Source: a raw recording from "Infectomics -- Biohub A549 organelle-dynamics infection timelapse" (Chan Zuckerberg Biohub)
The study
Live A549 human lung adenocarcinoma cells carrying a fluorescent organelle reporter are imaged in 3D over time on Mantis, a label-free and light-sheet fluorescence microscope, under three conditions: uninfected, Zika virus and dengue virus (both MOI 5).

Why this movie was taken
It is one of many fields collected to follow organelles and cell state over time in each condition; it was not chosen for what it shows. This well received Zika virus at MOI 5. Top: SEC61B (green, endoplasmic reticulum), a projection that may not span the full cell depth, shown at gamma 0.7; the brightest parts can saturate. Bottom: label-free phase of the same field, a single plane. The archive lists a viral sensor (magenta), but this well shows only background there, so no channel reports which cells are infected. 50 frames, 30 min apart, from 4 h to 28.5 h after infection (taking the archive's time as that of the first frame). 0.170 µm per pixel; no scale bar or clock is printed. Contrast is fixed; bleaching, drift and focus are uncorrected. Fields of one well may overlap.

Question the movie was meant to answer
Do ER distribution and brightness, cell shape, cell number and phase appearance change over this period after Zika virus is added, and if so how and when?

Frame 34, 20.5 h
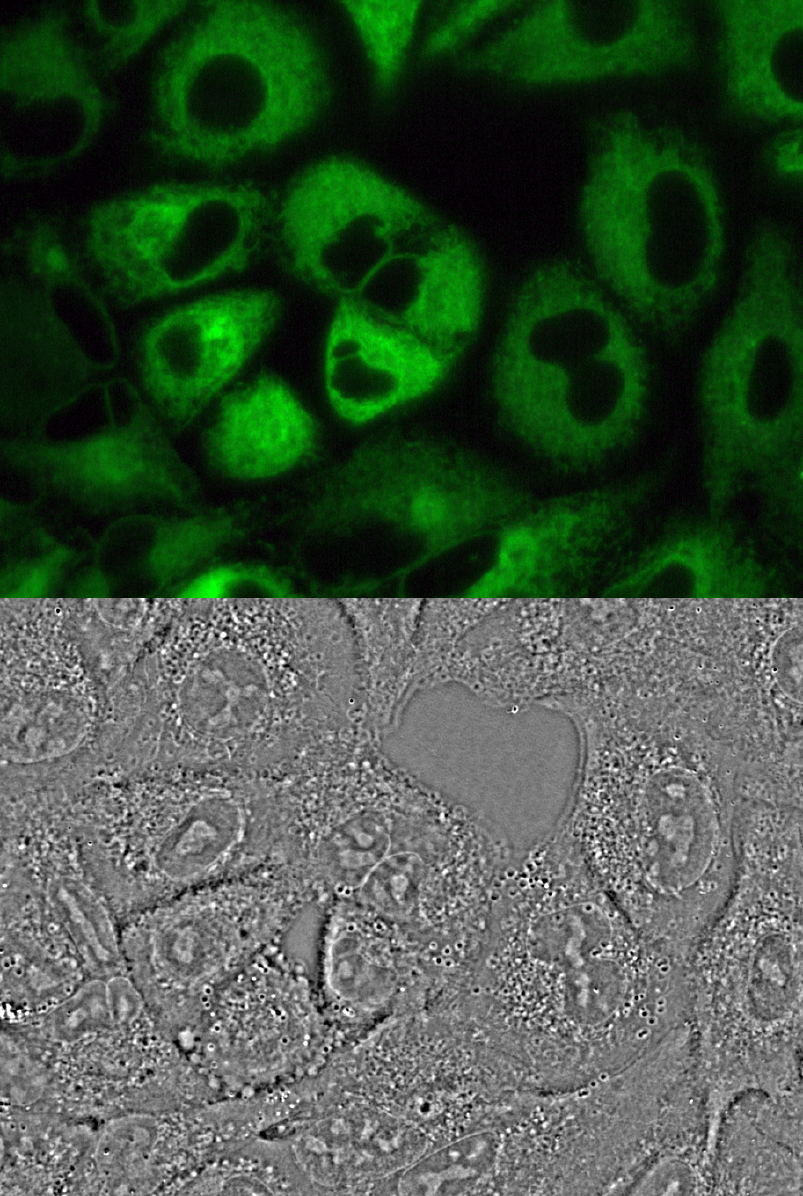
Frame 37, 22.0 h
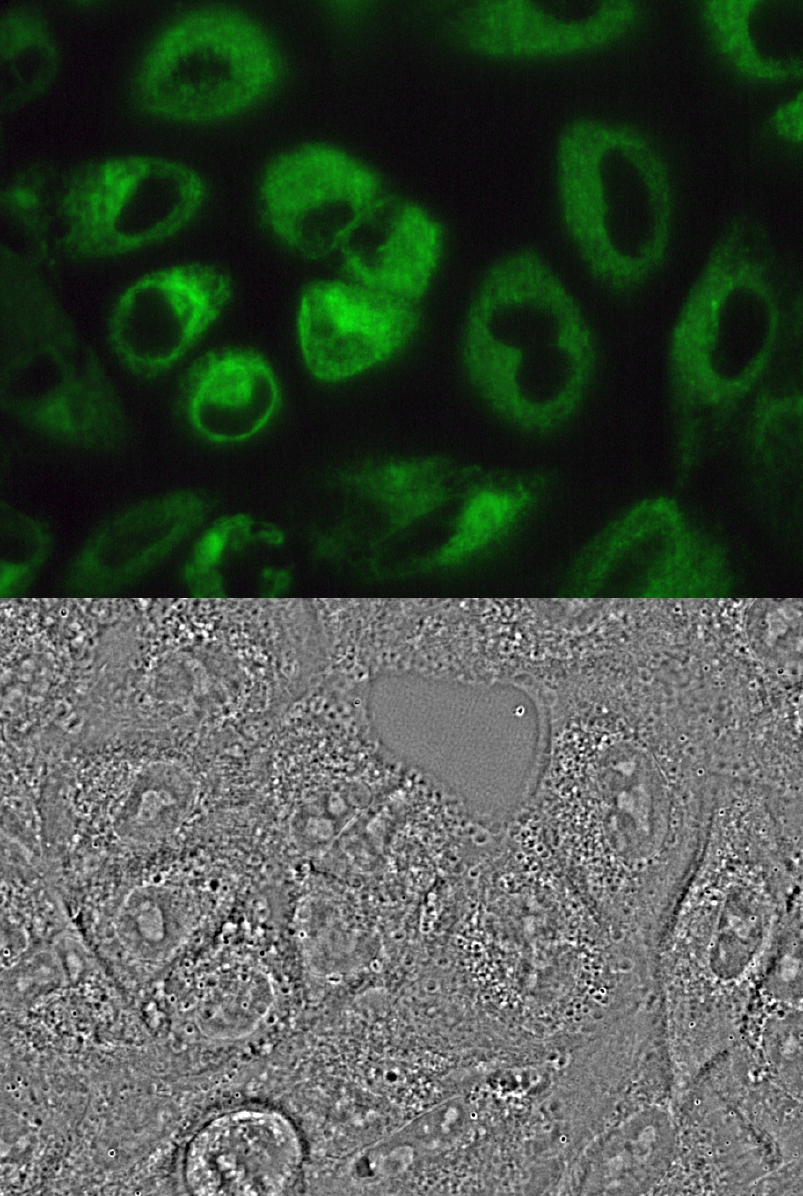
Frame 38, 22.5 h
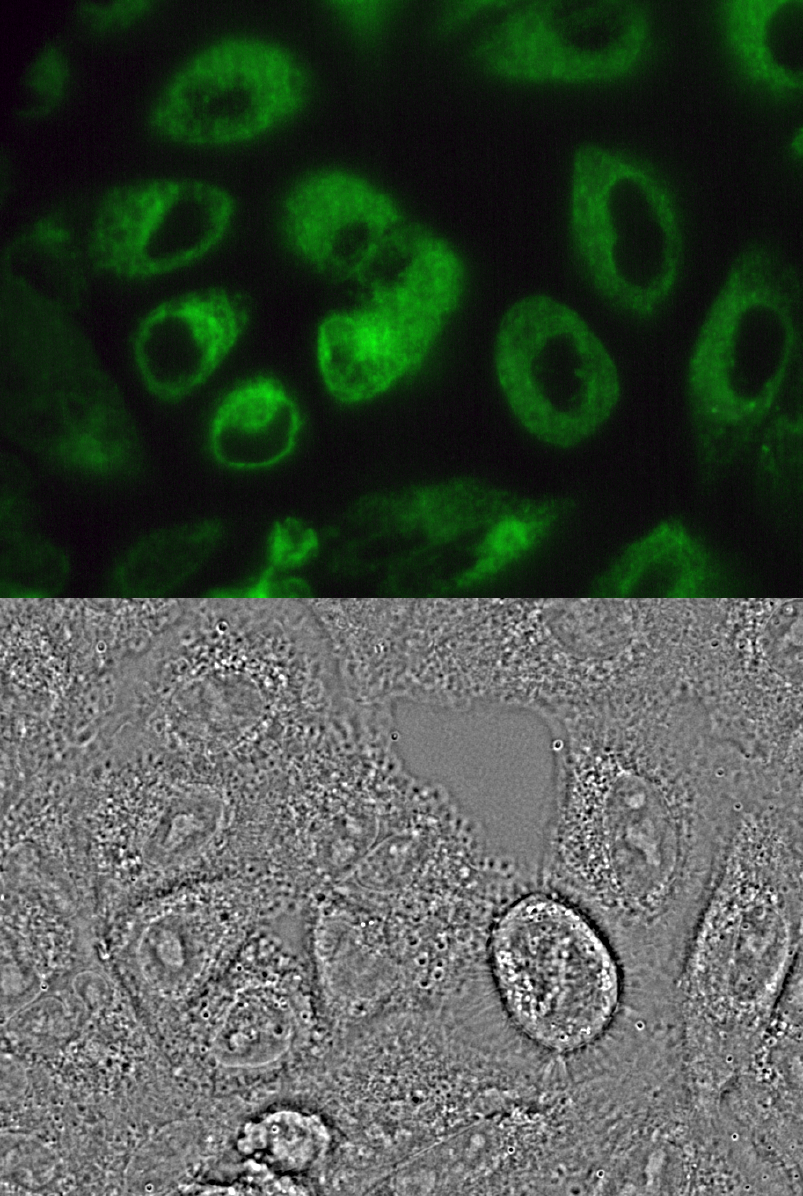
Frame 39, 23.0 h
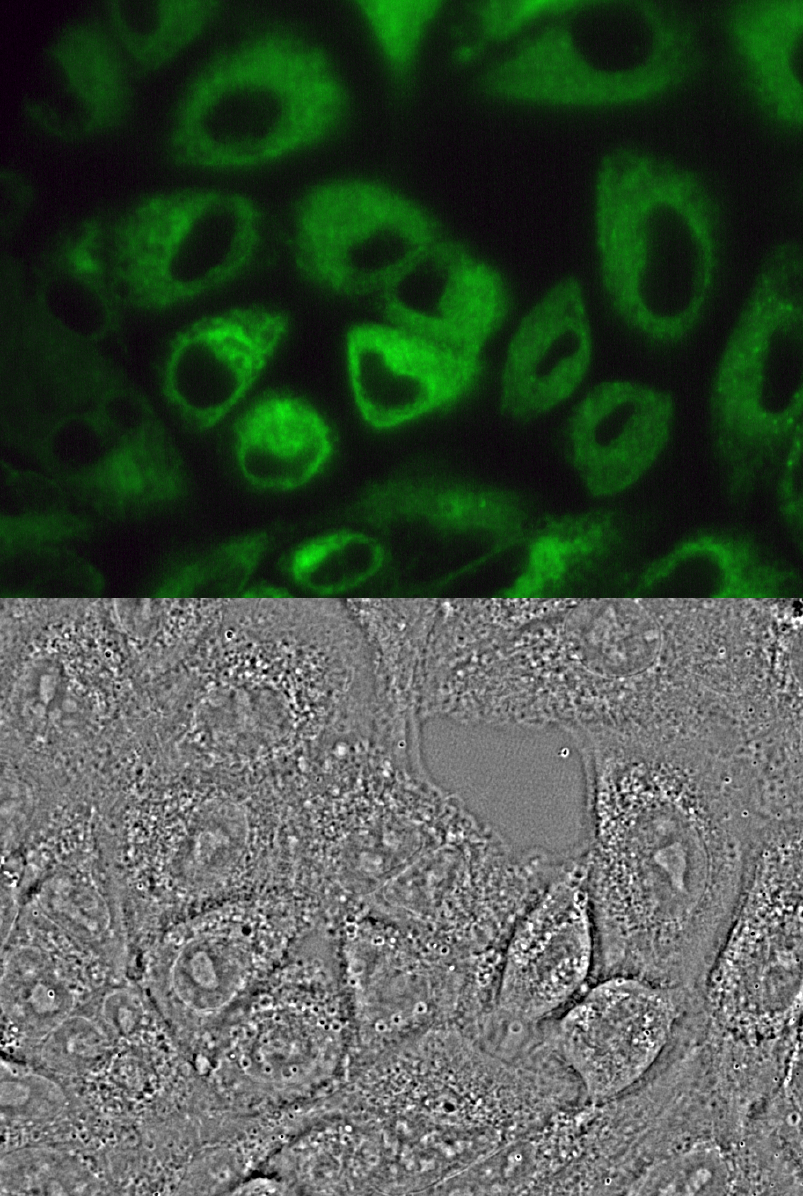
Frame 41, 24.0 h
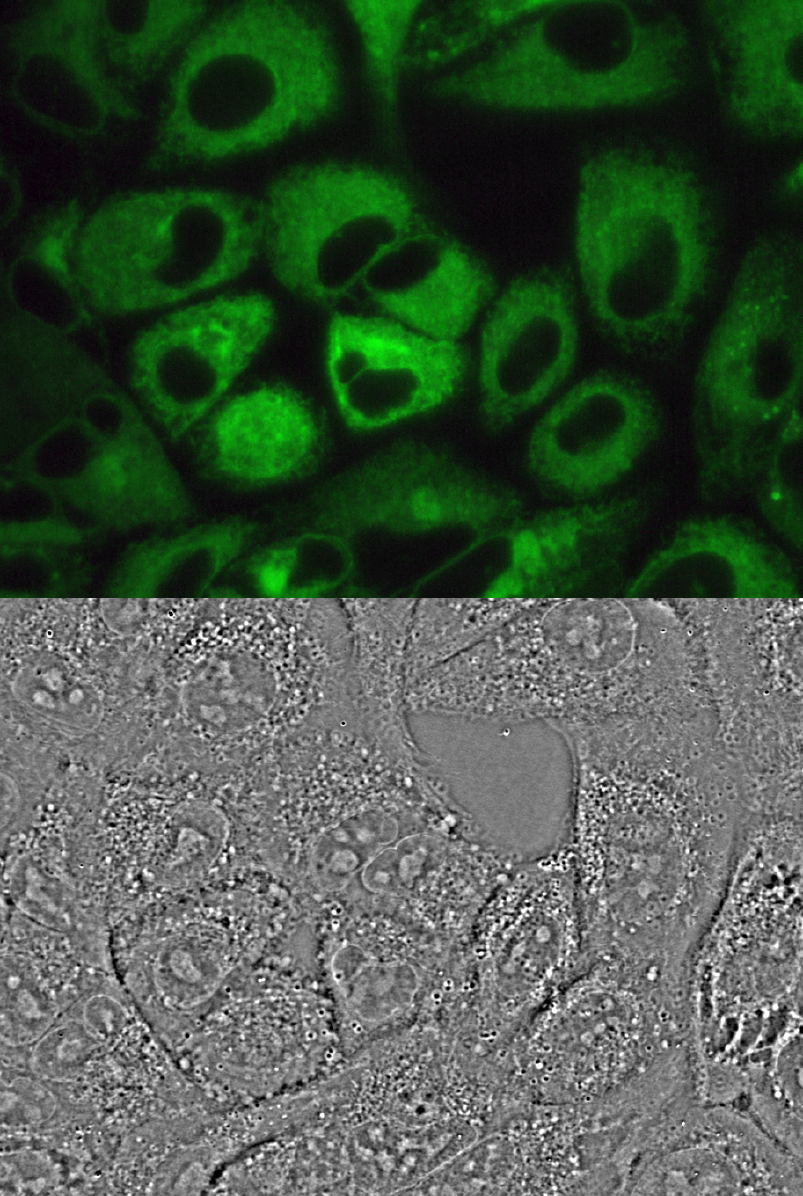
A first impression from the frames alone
ER coarsens into strands, then forms a lasting ring beside the nucleus in one daughter only. Seen: this daughter's ER gathers beside its nucleus by 20-20.5 h, packs into thick strands at 21.5-23.5 h, and shows a bright ring around a small ER-poor core from about 25 to 28.5 h. Her sister keeps a more even reticulum with only hints of coarser ER. The progression from patch to strands to ring is gradual and outlasts several section changes. Inference: ER may be caging the centrosome/Golgi region or a viral replication site. Since sisters share a mother infected or not by 9 h, their divergence could reflect unequal inheritance, later infection of one, or cell-cycle stage.

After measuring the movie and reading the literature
Zika well: ER gathers into nucleus-side ring
In a Zika-treated dish, the internal membranes of one daughter cell gathered beside its nucleus and became a bright ring-like mesh, while its sister showed a similar gathering that looked as if it mostly faded; this resembles the published way in which Zika remodels these membranes, but infection of these two cells was not shown.

What cannot be tested comes first: no channel reports infection, there is no z-stack or Golgi/centrosome stain, the uninfected fields come from one well, and only one sister pair was followed. Cause and core are therefore inferred.

What is seen: a cell divides at about 9 h and both daughters can be followed to 28.5 h. From about 19 h the lower daughter's ER brightens on one side of the nucleus, forms thick strands by 21.5-23.5 h, and from 24 h tightens into a small looped structure with dark holes that lasts to the end. The ratio of brightest to typical ER rises from about 1.5-2 to 3.2, then settles at 2.2-2.6. It survives linearising the display.

Two corrections. The sister gathers ER just as strongly (3.0 at f34-35), with a ring-like curl, before it appears to fade; so the patch is in 2 of 2 daughters and the lasting mesh in 1 of 2. The 'ring' changes form, and an automatic fit could not hold one core. The late numbers of the two sisters overlap, the sister exceeding her partner in some frames, so the divergence rests on shape judged by eye.

Could the projection have made it? The image is a projection that may not span the cell, and section changes at f26-38 alter each stage's look. They are unlikely to create a structure persisting ten frames, but could account for the sister's fading.

The likely cause is viral (about 75%). By eye, compact patches occur in at least 2 cells of another Zika field and at least 3 of a dengue field, and in 0 of 3 uninfected fields. Shuffled crops are weaker: 1/14 Zika nuclei (the known cell), 3/11 dengue, 0/25 uninfected. An automatic score also flagged uninfected cells, up to 4/43 late; of those viewed, most were edges or bright neighbours and one a broad cap. A spot detector did not separate the conditions.

The nearest paper opened, PMC8699624, describes a toroidal nucleus-side Zika viroplasm by 24 h, with centrosome and Golgi closely associated. Live imaging shows clusters converging between about 16 and 28 h (PMC10754076), and Sec61beta-GFP shows a bright crescent (PMC7708840). The reader's centrosome/Golgi cage and viral replication site are thus probably one structure. Dengue patches here are earlier than that paper's 48 h.

The record has no paper. Only the apparent sister divergence was not found in print, and one pair cannot establish it. A z-stack with dsRNA, Golgi and pericentrin stains over many sister pairs, infected and not, would decide.

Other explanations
1. Ordinary Golgi/centrosome area with normal ER round it, unrelated to virus (about 12%). For: nucleus-side position; one uninfected broad cap. Against: not seen earlier in this cell nor as a compact patch by eye in uninfected fields. Untested without markers.
2. Section or focus change, or the projection, revealing a different layer (about 6% as full explanation; may well contribute to the sister's fading). For: changes at f26-38, and the sister's loss falls at about f36-40. Against, for the lower cell: the structure persists 10 frames.
3. ER stress or pre-death change from another cause (about 7%). For: neighbours die late. Against: this cell stays attached to f50.
4. Unequal inheritance or later infection of one sister: cannot be told. Both begin a patch within about 1 h of each other, about 10 h after division, which argues weakly against only one being infected.
5. Saturation or display scaling: not the cause, since the structure remains in linearised images.

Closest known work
NEAREST: PMC8699624 (opened in passages): Zika condenses ER into a toroidal nucleus-side viroplasm, toroidal in 60% and spherical in 19% of infected SNB19 cells at 24 h; centrosome and Golgi MTOC closely associated, microtubules at the core; dengue similar but mature at 48 h. Same: shape, site, Zika timing. Differs: SNB19 cells, viral and organelle stains; no sister pairs in the passages read.
PMC10754076 (opened in passages): live ER imaging in Zika-infected HeLa; clusters from about 16 h grow, merge and converge beside the nucleus by about 28 h; most early clusters disappear as the main compartment forms. Same: sequence and timing. Differs: HeLa, different ER marker; no sister comparison in the passages read.
PMC7708840 (opened in passages): Sec61beta-GFP U87 cells, 48 h Zika, fixed: bright crescent round a dimmer perinuclear region overlapping dsRNA. Same marker protein.
PMC9640912 (opened in passages): live dengue reporter in U2OS; perinuclear ER signal rises in infected, not mock, cells.
PMC13517270 (not opened; search result only): Zika NS3 drives a replication-compartment-like structure.
LEFT AS NEW: only the sister pair that starts together and appears to diverge; two searches found no flavivirus report of it. It is n = 1 and not established.

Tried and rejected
Whole-field bright-spot detector: did not separate virus from uninfected fields (peaks per frame >1.5 at f35-50: main 9.75, other Zika 6.25, dengue 7.25, uninfected 4.25, 4.75, 5.00; earlier windows overlap fully), as it picks rims, debris and edges. Overlap tracking failed and was replaced by hand-placed nuclear positions. Ring fitting was unstable. Nuclei-centred scoring gave uninfected hits; one of 12 late ones, and the early ones, were not viewed. Phase: a granular area lies beside the nucleus at the ring, but the sister has granules too, so it does not identify the core. The shuffled-crop reading was only partly blind, since the main cell was already known and the fields had been seen. Two virus-well and control sets remain thin: three further Zika fields were not opened.

